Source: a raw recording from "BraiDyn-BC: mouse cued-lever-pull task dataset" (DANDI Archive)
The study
The dataset pairs wide-field calcium imaging of mouse dorsal cortex with behaviour over 15 sessions in which water-restricted, head-fixed mice learn to pull a lever after a tone for water. The same mice were also imaged at rest and, after training, under anaesthesia with sensory stimuli.

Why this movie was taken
It is one of many resting-state recordings, made after training day 1 with the mouse awake and satiated; no tones or rewards, lever free to pull. Female VGluT1-Cre::Ai162, 193 days old; GCaMP6s in excitatory neurons reports population activity, not single cells. Seen through intact skull: olfactory bulbs top, visual cortex bottom, left hemisphere left. Left panel: blue-excited fluorescence, fixed contrast. Right panel: blue minus violet dF/F (brighter = more active; some vessel signal remains), against each pixel's 25th percentile, -7.6% to +35.0%. Excerpt 0-59.4 s, 199 frames about 0.3 s apart, each averaging 9 raw frames; no spatial scale. Lever-pull bouts: 3.9-7.6, 10.8, 12.1-15.8, 18.7-19.2, 20.9, 24.3-25.0, 31.3-31.5, 32.9-35.6, 36.6, 39.6-40.1, 41.2-42.7, 46.9, 49.4-50.3, 56.4-59.4 s. Licks: 3.8-4.2, 10.7, 18.8, 24.3, 31.4, 39.6-39.8, 49.5, 56.6-57.2 s. Unselected; may be uneventful.

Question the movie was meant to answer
How does activity across the dorsal cortex vary over time without cues or rewards, and does it relate to spontaneous pulling, licking or body movement?

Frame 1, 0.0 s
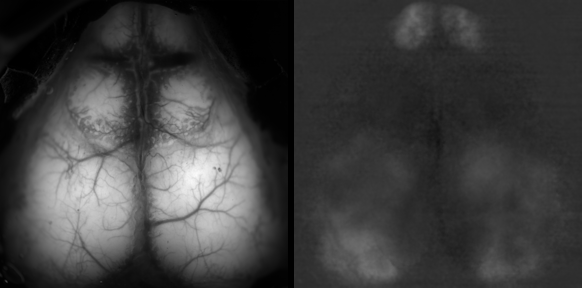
The excitatory neurons of the mouse dorsal cortex and olfactory bulbs carry GCaMP6s, which brightens when spiking lets calcium into the cell, so each patch of signal sums many somata, dendrites and axons. The areas exchange long-range projections, including callosal ones between hemispheres. Ascending neuromodulators set their excitability, so activity continues without cues or rewards. In other awake mice, movement and arousal often engage much of the cortex at once. Here the thirst-sated animal can pull or lick at will, which tests how far this ongoing activity follows its own actions. Surface vessels and the midline sinus absorb light and stand out dark in the raw fluorescence. Blood volume can therefore mimic activity, and the violet subtraction removes only part of that.

At this moment the cortex is in a quiet, patchy state, before the first recorded pull or lick. Both olfactory bulbs are clearly above their low baseline, probably from sniffing-related input, although breathing is not measured. Posterior, presumably visual, cortex is moderately active on both sides, more so on the left. A weaker patch lies in the right medial parietal or somatosensory region, with a fainter left counterpart. Frontal motor cortex sits near or slightly below baseline, consistent with no pulling now. One frame cannot tell whether these patches are rising or fading.

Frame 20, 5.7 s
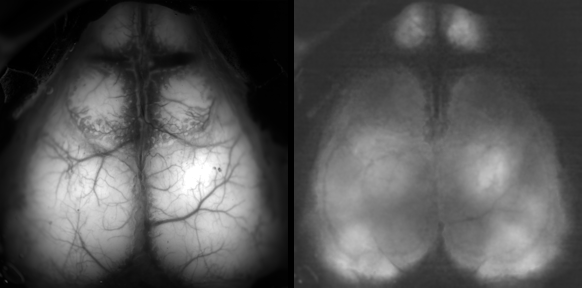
The cortex has moved from local, shifting activity into a broad bilateral active state as the mouse begins to pull, lick and move its body. Before any pull, visual cortex on both sides flared to almost 20% at about 0.9 s, with right lateral cortex, and then faded. The body load sensor was nearly silent then, so whole-body movement does not explain that flare. By 3 s weak activity remained there and in frontal and lateral cortex, while medial parietal cortex was low. At pull and lick onset (3.8-3.9 s) the rise was diffuse, and frontal cortex reached about 12% at 4.2 s. As the pull continued, frontal activity fell back to about 5%, paired medial parietal patches, probably limb or trunk somatosensory cortex, brightened strongly, the right more than the left, and visual cortex rose again.

This order suggests a widespread arousal and movement drive, or mouth and forelimb motor output at the start, with sensory feedback from the body following, though GCaMP6s is too slow to prove it. The olfactory bulbs fell to or below baseline, then recovered by 4.8 s as body movement began, perhaps through sniffing. The sinus and its tributaries flashed at onset, which indicates blood or brain movement rather than spiking.

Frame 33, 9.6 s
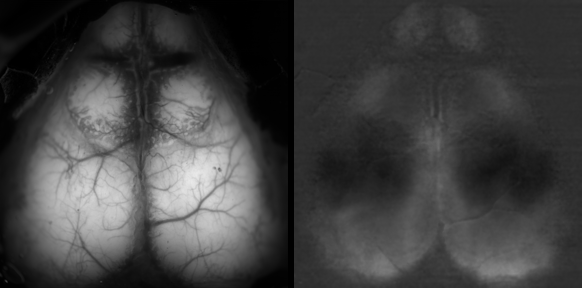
The somatosensory and parietal cortex stays engaged while the lever is pulled, then shuts down to below baseline once pulling stops. Through 7.8 s the paired limb or trunk patches remain strong, and the left one grows until the two sides nearly match, as expected if both sides of the body are moving; the body load sensor is then well over twice its session average. The pull ends at 7.6 s and body movement drops away; the patches are fading by 8.4 s and nearly gone by 9.0 s. GCaMP6s itself decays slowly, so spiking probably fell earlier and faster.

The areas do not all switch off together. The olfactory bulbs fall almost in step with the parietal patches, reaching baseline at 9.0 s, which suggests that both follow body movement, directly or through breathing. Anterolateral frontal cortex instead rises on both sides at 8.4-9.0 s, without a recorded lick or pull, then weakens; visual cortex declines more gradually.

By 9.6 s the trough spreads laterally beyond the former patches. Reduced firing could produce it, but so could incompletely subtracted absorption from a delayed blood-volume rise. The sinus flash at 6.3-6.9 s is likewise vascular or motion-related.

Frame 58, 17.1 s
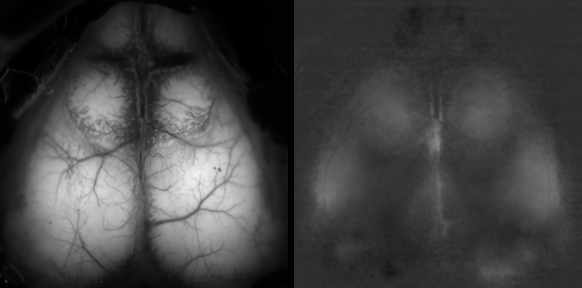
The cortex recruits areas from front to back before the next action, then settles into sustained somatosensory activity and ends the pull with a frontal flash. At 9.9-10.2 s, before any pull or lick, frontal motor cortex rises on both sides, followed by lateral cortex; by 10.8 s, with a brief pull and lick, activity covers nearly all cortex and the trough has disappeared. Cortical activity that precedes self-initiated lever pulls is known in mice (PMC9671502), so preparation is plausible, as is earlier unrecorded mouth or limb movement. The activity has largely faded by 12.0 s.

During the 12.1-15.8 s pull, the paired limb or trunk patches strengthen while frontal cortex stays near baseline, so holding or moving the lever seems to engage body-sensory cortex more than motor cortex here. The olfactory bulbs are strongly active until about 15.0 s.

At 15.6 s, just before the lever is released, anterolateral frontal cortex flashes to 20-25% on both sides; it halves within 0.3 s and is gone by 16.2 s. Release or a mouth movement could drive this. By 17.1 s weaker activity lies more medially in frontal cortex and in lateral, probably whisker, cortex, while the bulbs have fallen to baseline. No pull or lick accompanies it; unrecorded whisking might.

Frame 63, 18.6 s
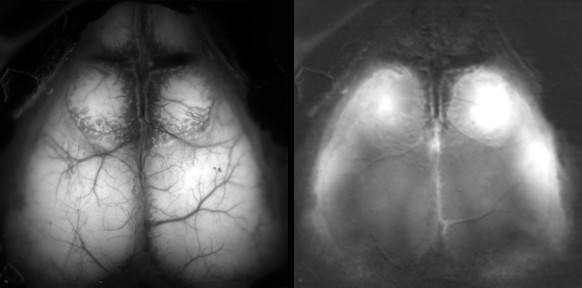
The frontal and lateral cortex fell quiet, then rose into a strong burst beginning just before the next pull (18.7 s) and lick (18.8 s). Frontal and lateral activity faded by 17.7 s, and lateral somatosensory cortex sank below baseline on both sides by 18.0 s; lower firing or delayed blood absorption could both explain this. Weak right posterior visual activity persisted.

At 18.3 s excitatory activity had already returned in both frontal areas and along the lateral cortex. By 18.6 s these were intense, above 30% in anterolateral frontal cortex and most of all on the right, while medial parietal cortex rose less and the bulbs stayed low. The pattern suggests anterolateral motor and mouth or whisker sensory cortex. In other mice the anterolateral motor cortex contains a face and mouth field active during spontaneous licking (PMC10255067), so preparation for the lick, or face and forelimb movement too small to register, could drive it. Vessel edges sharpened, but the brain shifted far too little to create so broad and smooth a rise; a vascular contribution cannot be excluded.

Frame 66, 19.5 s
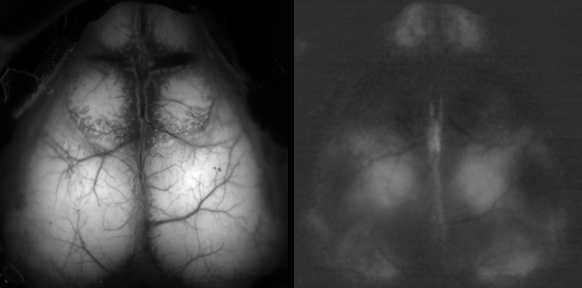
The cortex drops out of the frontal and lateral burst around this brief pull and lick, leaving body-sensory cortex as its active part. Frontal and lateral activity halves by 18.9 s, and by 19.5 s these regions are near or below baseline. Meanwhile the paired limb or trunk patches hold at about 11-13%, so they emerge from under the burst rather than newly switching on, and stand out alone by 19.5 s, with weaker arms reaching anterolaterally, perhaps into forelimb cortex. Their persistence after the pull ends at 19.2 s fits limb feedback plus slow GCaMP6s kinetics, or movement the lever did not register.

A frontal halving in about 0.3 s is at the quick end of reported GCaMP6s half-decays, roughly 0.4-0.65 s in another mouse line (PMC4177405). Firing must therefore have stopped abruptly, and a growing blood-absorption signal may steepen the fall. The sinus signal fades later, so vascular effects have a different time course.

The olfactory bulbs recover modestly from 18.9 s, possibly with sniffing, while posterior visual cortex changes little.

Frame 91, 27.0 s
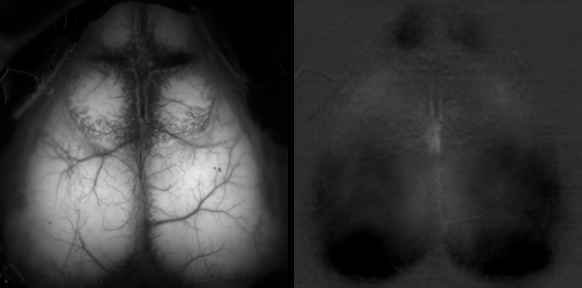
The cortex passes through two cycles of engagement and posterior shutdown. Frontal and lateral cortex first sink below baseline at 20.1-20.4 s while the body-sensory patches outlast them. At 20.7 s anterolateral frontal cortex is active on both sides, and at 21.0 s, with the brief 20.9 s pull, activity shifts to medial frontal, far lateral and midline posterior cortex, sparing the limb or trunk patches.

By 21.9 s frontal activity is weak and lateral and visual cortex are far below baseline. The left hemisphere recovers first, and right lateral cortex is still low at 23.4 s. Another nearly global burst peaks at 24.0 s, just before the 24.3-25.0 s pull and 24.3 s lick, and is strongest in medial frontal and right lateral cortex; it fades during that pull to leave limb or trunk patches and active bulbs by 25.2 s. At 25.8 s activity lingers mainly in left frontal and lateral cortex and the bulbs. A smaller frontal rise comes at 26.4 s without a pull or lick; by 27.0 s the bulbs are below baseline and the posterior trough is back.

Troughs about 1 s after bursts fit delayed blood-volume absorption, but reduced firing is also possible. They are deepest in visual cortex, not where activity had been strongest, so a purely local blood response is not a complete explanation.

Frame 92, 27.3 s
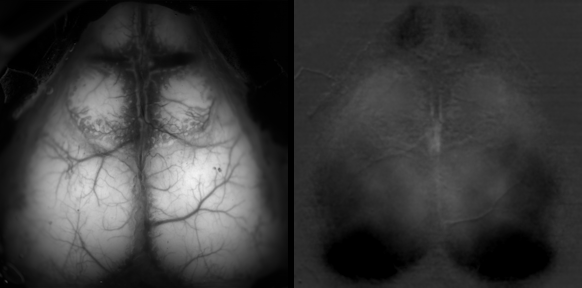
The cortex starts to recover from its trough while visual cortex stays shut down, so the posterior areas uncouple. Within 0.3 s, signal returns weakly in medial parietal and neighbouring body-sensory cortex on both sides, reaching slightly above baseline, and frontal cortex also rises a little. Far lateral cortex remains low, and the visual areas stay strongly suppressed, even slightly deeper and more sharply bounded, at the display floor. The bulbs remain below baseline.

No pull or lick is recorded here, more than 2 s after the last one. A weak return of shared excitatory drive is plausible, perhaps with small unrecorded face or whisker movement, since body load is below its session average. Large veins gain sharper edges, but the brain shift is too small to produce the regional rise. Opposite trends in adjoining areas argue against a single cortex-wide blood or illumination change. The visual trough could reflect reduced firing, regional blood volume or both; this signal cannot separate them.

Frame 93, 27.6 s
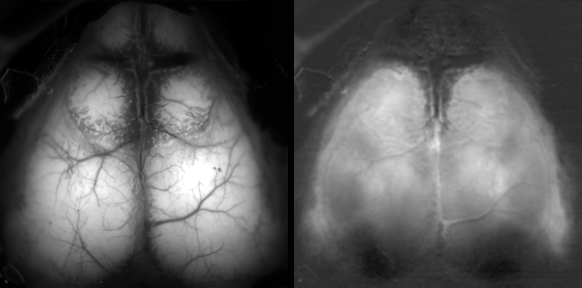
The excitatory neurons of both hemispheres join a nearly global burst more than 2 s after the last recorded pull or lick and well before the next. Within 0.3 s frontal motor cortex, the paired limb or trunk patches and far lateral cortex all rise well above baseline, by about 15-25%, and raw fluorescence brightens too. The weak return at 27.3 s was therefore probably the leading edge of this burst. Body load is below its session average, so a large postural movement is unlikely; a face or tongue movement, an arousal pulse, or internally generated synchrony remain possible. Some other GCaMP6 mouse lines show large, brief, interictal-like flashes over much of cortex, often sparing visual areas (PMC5604087). This line was not tested there, and only electrical recording could decide.

Visual cortex also climbs off the display floor, though its core stays below baseline on both sides. This weakens my "uncoupling" reading: the shared drive may reach visual cortex but add to a slower trough, neural or blood-related. The bulbs recover only to about baseline, so they participate little. The sinus brightens as well, so blood may add to the jump, but brain displacement is far too small to create it.

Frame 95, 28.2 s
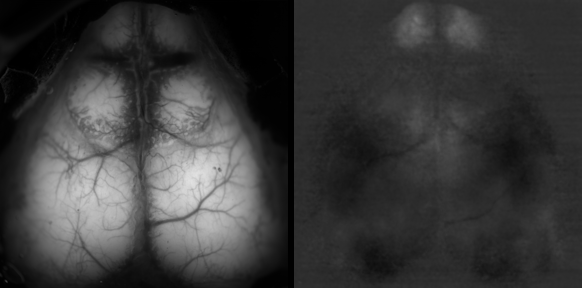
The cortex drops out of the global burst within 0.6 s, and the olfactory bulbs switch on as it does. By 27.9 s the signal has fallen by more than half across frontal, body-sensory and lateral areas, and raw fluorescence dims too. By 28.2 s only weak patches remain beside the midline, while lateral, probably somatosensory, cortex is below baseline on both sides. A halving in less than 0.3 s exceeds usual GCaMP6s decay, so besides an abrupt end of firing a negative signal, probably blood absorption or the older trough, must be pulling it down. The sinus stays bright at 27.9 s and fades later.

The lateral trough comes very soon for a blood response to this burst; it may be the earlier trough unmasked, or reduced firing. Visual cortex darkens again at 27.9 s, then its trough shrinks to smaller cores by 28.2 s while the rest still falls, so it partly follows its own time course.

The bulbs rise on both sides, perhaps with renewed sniffing, so their drive is not simply the cortical one. No pull or lick accompanies the change.

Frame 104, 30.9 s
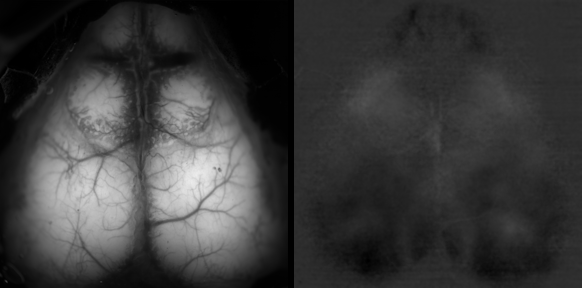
The cortex plunges into its deepest trough so far, then recovers from front to back. By 28.8 s lateral and body-sensory cortex sit at the display floor on both sides, with visual cortex less affected, so the lateral dip at 28.2 s was probably this trough's leading edge. The bulbs stay strongly active, which rules out uniform dimming.

The trough follows the 27.6 s burst by about 1.2 s and is deepest where that burst was strong, so delayed blood absorption fits better than it did at 21.9 s; post-burst silence could add to it.

Anterolateral frontal cortex is back at baseline by 29.1 s, and by 29.4 s far lateral cortex is nearing it, leaving paired parietal troughs. Renewed excitatory drive probably helps this quick recovery. The bulbs drop abruptly below baseline.

Frontal activity dips at 30.0 s, makes a small bilateral peak of about 6% at 30.3 s, and is already weaker at 30.6-30.9 s, while parietal cortex recovers and posterior visual cortex stays low around a small right-sided active patch. The small peak comes 1 s before the 31.3 s pull; it could be early preparation, but it does not build towards the action.

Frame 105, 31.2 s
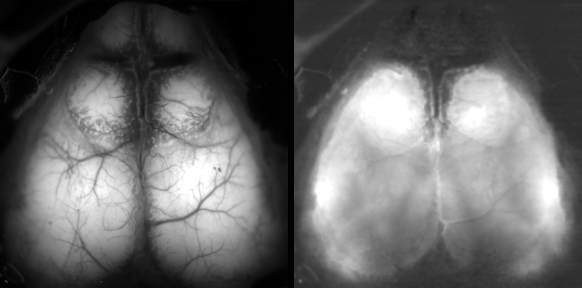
The excitatory neurons of both hemispheres join the broadest, strongest burst so far, essentially at the 31.3 s pull and 31.4 s lick. Anterolateral frontal cortex and a far lateral, perhaps whisker, mouth or auditory, strip on each side approach the display ceiling. Body-sensory cortex rises more moderately, and visual cortex least, perhaps because its slow trough still offsets the rise. Frontal activity is slightly stronger on the left. The weak frontal activity at 30.3-30.9 s was not building beforehand, so this burst starts abruptly rather than by ramping. Each frame averages about 0.3 s and this one overlaps both actions, so preparation cannot be separated from movement or licking; the anterolateral frontal focus would suit mouth or forelimb motor cortex.

The olfactory bulbs stay near baseline, which argues against a uniform illumination change. The sinus and the tissue outside the brain brighten too, probably through scattered cortical light and perhaps blood, but brain displacement is negligible. The sharp rear edge of the frontal signal follows the bone and vessel boundary in raw fluorescence, so it need not mark an area border.

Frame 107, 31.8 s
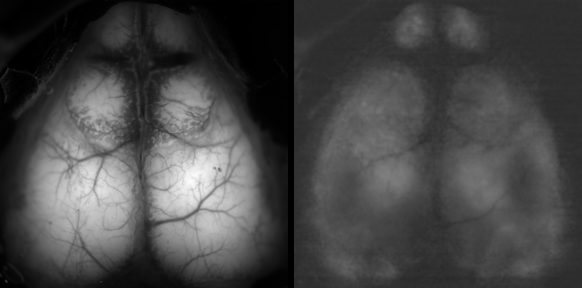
The cortex drops out of the global burst within 0.6 s of its peak, leaving the limb or trunk body-sensory cortex as its most active part. Frontal and far lateral activity roughly halves by 31.5 s, as the brief pull and lick finish, and is weak by 31.8 s. The paired medial parietal patches also dim but more slowly, so they emerge from under the shared signal rather than newly switching on. Sustained limb feedback probably maintains them. Lateral somatosensory cortex beside them and medial visual cortex return to near baseline, without a deep trough so far.

This repeats the handover at 19.5 s. The loss, more than half in each of the later 0.3 s steps, is again quicker than GCaMP6s decay alone would usually give, so a negative blood signal may already be adding to an abrupt end of firing. The sinus stays bright at 31.5 s and fades later.

The olfactory bulbs emerge faintly at 31.5 s and are clearly active on both sides by 31.8 s. As at 28.2 s, they rise while cortex falls, perhaps because sniffing resumes after the movement.

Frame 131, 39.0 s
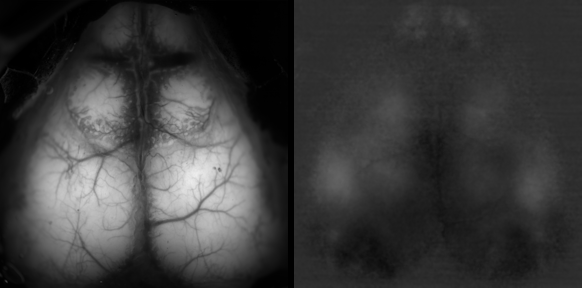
The cortex again enters a long body-sensory state during a sustained pull, then shifts to a lateral and frontal pattern after it. A delayed trough arrives first: by 32.4 s, about 1.2 s after the burst and before the pull starts at 32.9 s, nearly all cortex is below baseline, and it is already lifting at 33.0 s, visual cortex last. By 34.2-35.4 s the limb or trunk patches are strong on both sides and visual cortex has risen, while anterolateral frontal cortex stays low, as in the 12.1-15.8 s pull. Body load is then nearly three times its session average, and the bulbs peak at 35.4 s. The sinus swings from dark to bright, so blood or motion contributes nearby.

At 36.6 s a brief pull without a lick brings no visible global burst, so pulling alone is not sufficient for one. Body-sensory and visual activity fades by 37.8 s, with the bulbs below baseline.

By 39.0 s, 0.6 s before the next pull and lick, paired lateral patches, probably whisker cortex, are active with weaker medial frontal ones, while visual cortex is suppressed. Whisker sensory and motor areas are known to be interconnected, so unrecorded whisking is plausible; preparation is another possibility.

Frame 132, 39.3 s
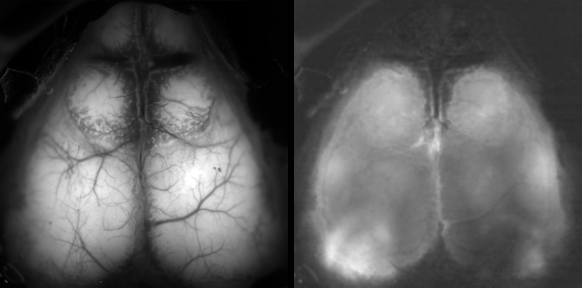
The excitatory neurons of both hemispheres join another nearly global burst, beginning just before the 39.6 s pull and lick. Within about 0.3 s the whole frontal cortex brightens, and the far lateral strips strengthen over the patches active at 39.0 s, which may have been an early phase of this burst or a separate whisker-related state. Preparation or an unrecorded face, whisker or postural movement could drive it.

Unlike at 31.2 s, visual cortex is among the strongest areas, and very unequally: left posterolateral visual cortex goes from its trough to the strongest signal in the field, while the right shows a smaller lateral patch and stays weak medially. Visual cortex mainly serves the opposite eye, so something seen on the right is possible, but no stimulus is recorded. Unequal spread of the burst is another possibility; the brain shift is too small to explain it.

The olfactory bulbs stay near baseline as cortex rises. The sinus brightens too, so blood may add to the jump.

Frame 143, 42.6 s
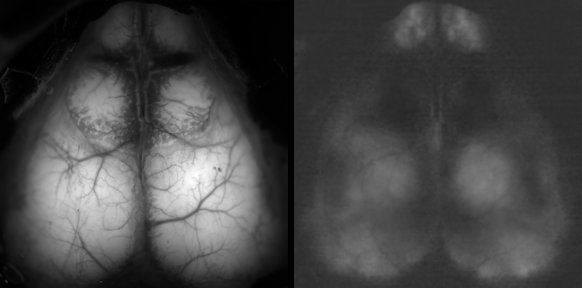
The cortex again hands over from a global burst to body-sensory cortex, this time with strong activity in both visual cortices. By 39.9 s frontal activity has halved and the limb or trunk patches emerge, with lower lateral somatosensory cortex beside them. The patches peak with visual cortex at about 40.5-40.8 s, between the pulls ending at 40.1 s and starting at 41.2 s, and the bulbs follow within about 0.3 s. The load sensor is at twice its session average, so the body is moving although the lever is not, and slow GCaMP6s decay adds to this; in other awake mice, movement and arousal also raise visual activity.

The new pull brings a sinus flash but no lick and no global burst. Frontal cortex is at or just below baseline from 41.1 s. Body-sensory and visual signals then fade during the pull but are still clear, near 10%, at 42.6 s, the right patch slightly outlasting the left, so pulling does not by itself sustain them.

The left visual flare at 39.3 s faded at about the pace of the frontal burst, to roughly a third by 39.9 s, before visual activity returned on both sides. It was therefore probably part of that burst; whether anything was seen cannot be told.

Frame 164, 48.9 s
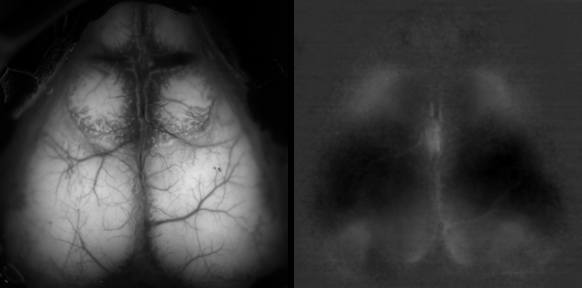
The cortex shifts from body-sensory to frontal and lateral activity once pulling stops (42.7 s), then fires a series of bursts. By 43.8 s the limb or trunk patches are gone, the bulbs are below baseline, and anterolateral frontal and far lateral cortex are rising on both sides. They climb for about a second and then jump at 45.0-45.3 s to more than 25% in frontal cortex, spreading medially, before collapsing by 45.9 s. No pull or lick is recorded and body load is low; unrecorded face or tongue movement or internally generated synchrony is possible.

Around the brief 46.9 s pull, frontal activity has faded and the bulbs and visual cortex are active. At 47.4 s, half a second after that pull, a nearly global burst follows without a lick and includes somatosensory cortex. At 48.3 s anterolateral frontal cortex alone flashes to about 20% on both sides, while visual cortex passes through a brief trough.

Somatosensory cortex reaches the display floor at 48.6 s, about 1.2 s after the 47.4 s burst, so delayed local blood absorption fits, with post-burst silence as the alternative. At 48.9 s the frontal flash is fading, not building towards the next pull.

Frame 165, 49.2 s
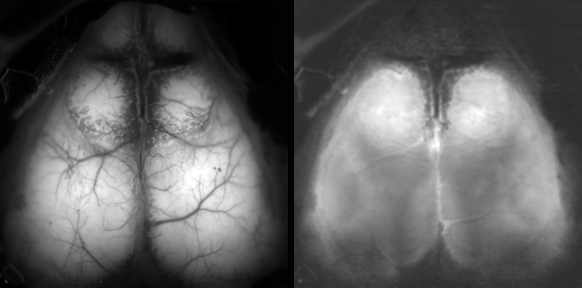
The excitatory neurons of both hemispheres join another nearly global burst, in the frame that overlaps the 49.4 s pull and just precedes the 49.5 s lick, so lead and feedback cannot be separated. Frontal motor cortex rises most, to nearly 30% on both sides, and the far lateral strips brighten strongly. The anterolateral frontal patches at 48.9 s were the tail of the 48.3 s flash, so this burst starts abruptly and extends over medial frontal cortex as well. Preparation, the mouth and forelimb movement itself, or an unrecorded face or postural movement could drive it.

Somatosensory and parietal cortex climbs from far below to clearly above baseline, yet stays dimmest where the trough lay, especially on the right. A shared rapid drive adding to a slower local depression, neural or blood-related, would explain this. Posterior visual cortex rises only modestly.

The olfactory bulbs stay near baseline, again arguing against uniform brightening. The sinus brightens and scattered light reaches tissue outside the brain, so blood may add to the jump, but brain displacement is too small to create it.

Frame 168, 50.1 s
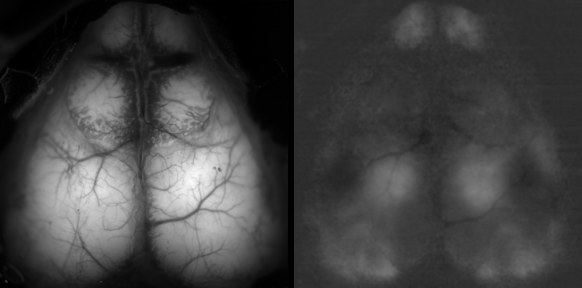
The cortex hands over from the global burst to body-sensory cortex while the pull (49.4-50.3 s) is still under way. Frontal and far lateral activity falls in steps from 49.5 s and is near baseline by 50.1 s. The limb or trunk patches do slightly more than emerge this time: both cores edge up at 49.8 s while frontal cortex dims by half, so local excitatory drive, probably limb feedback, has likely been added. The right matches or slightly exceeds the left by 50.1 s, even as both dim. Lateral somatosensory cortex beside them falls to about baseline, so the response is regionally selective, though blood absorption may deepen that contrast.

The olfactory bulbs rise from 49.5 s, around the lick, and are clearly active by 49.8-50.1 s, as body movement increases, again perhaps through sniffing. Posterior visual cortex is modestly active on both sides as its surroundings fall. The sinus is still bright at 49.8 s and near baseline at 50.1 s, so a vascular signal may exaggerate the final 0.3 s drop.

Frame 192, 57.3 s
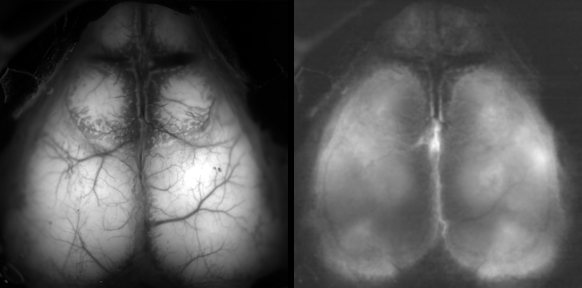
The cortex winds down after the pull, passes through a quiet phase into what is probably a whisker state, then re-enters a nearly global active state with the next pull and licks. At 51.3 s, a second after the pull ends, limb or trunk patches persist and the bulbs are strong, while frontal cortex is below baseline. Body load is still well above average, so the body, not the lever, best explains the patches. The frontal trough follows the frontally strong 49.2 s burst by about 2 s, which fits delayed blood absorption or reduced firing. By 52.5 s nearly all cortex is low and the body is almost still.

A right lateral patch appears at 54.9 s and peaks at 55.5 s; the left joins by 55.8-56.1 s, with small medial frontal patches, much as at 39.0 s. These lie in probable whisker cortex and last over a second while body load is low, so unrecorded whisking without body movement is plausible.

As the pull starts at 56.4 s visual cortex rises first, then lateral and body-sensory cortex, and frontal cortex last. At 57.3 s all are active, the bulbs only slightly. The build-up over about 0.9 s is slower than the earlier bursts; the very bright sinus shows a vascular contribution nearby.

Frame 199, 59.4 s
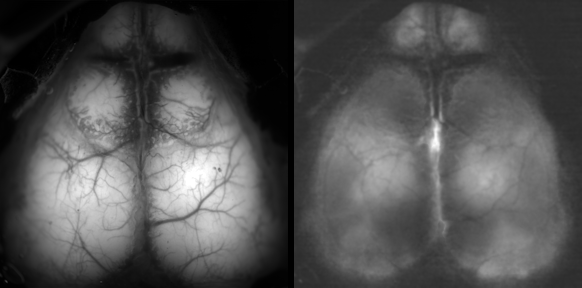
The cortex hands over from global activity to body-sensory cortex while the pull continues (56.4-59.4 s). Frontal and far lateral cortex, with a hot spot on the right that may be mouth or whisker cortex, stay strong at 57.6 s although licking ended at 57.2 s. They then fade over about 1.5 s, a pace that suits GCaMP6s better than the abrupt collapses did. The paired limb or trunk patches persist at almost 20% and extend anterolaterally by 58.8 s, as expected from continuing limb feedback, while visual activity weakens.

The sinus dims from 57.6 to 57.9 s while the cortex stays bright, so blood or motion contributes little to that cortical state. The sinus keeps flickering, and the slight frontal rise at 59.4 s accompanies its return, so I would not call that rise neural.

The olfactory bulbs climb from 57.9 to 58.5 s and stay active as body load reaches nearly three times its session average, so they follow the moving body, perhaps through sniffing or faster breathing. Across the excerpt, body-sensory cortex and bulbs track body movement closely, frontal cortex does not, and frontal bursts accompany every lick but also occur without recorded actions, so unmeasured mouth movement or arousal probably matters too.

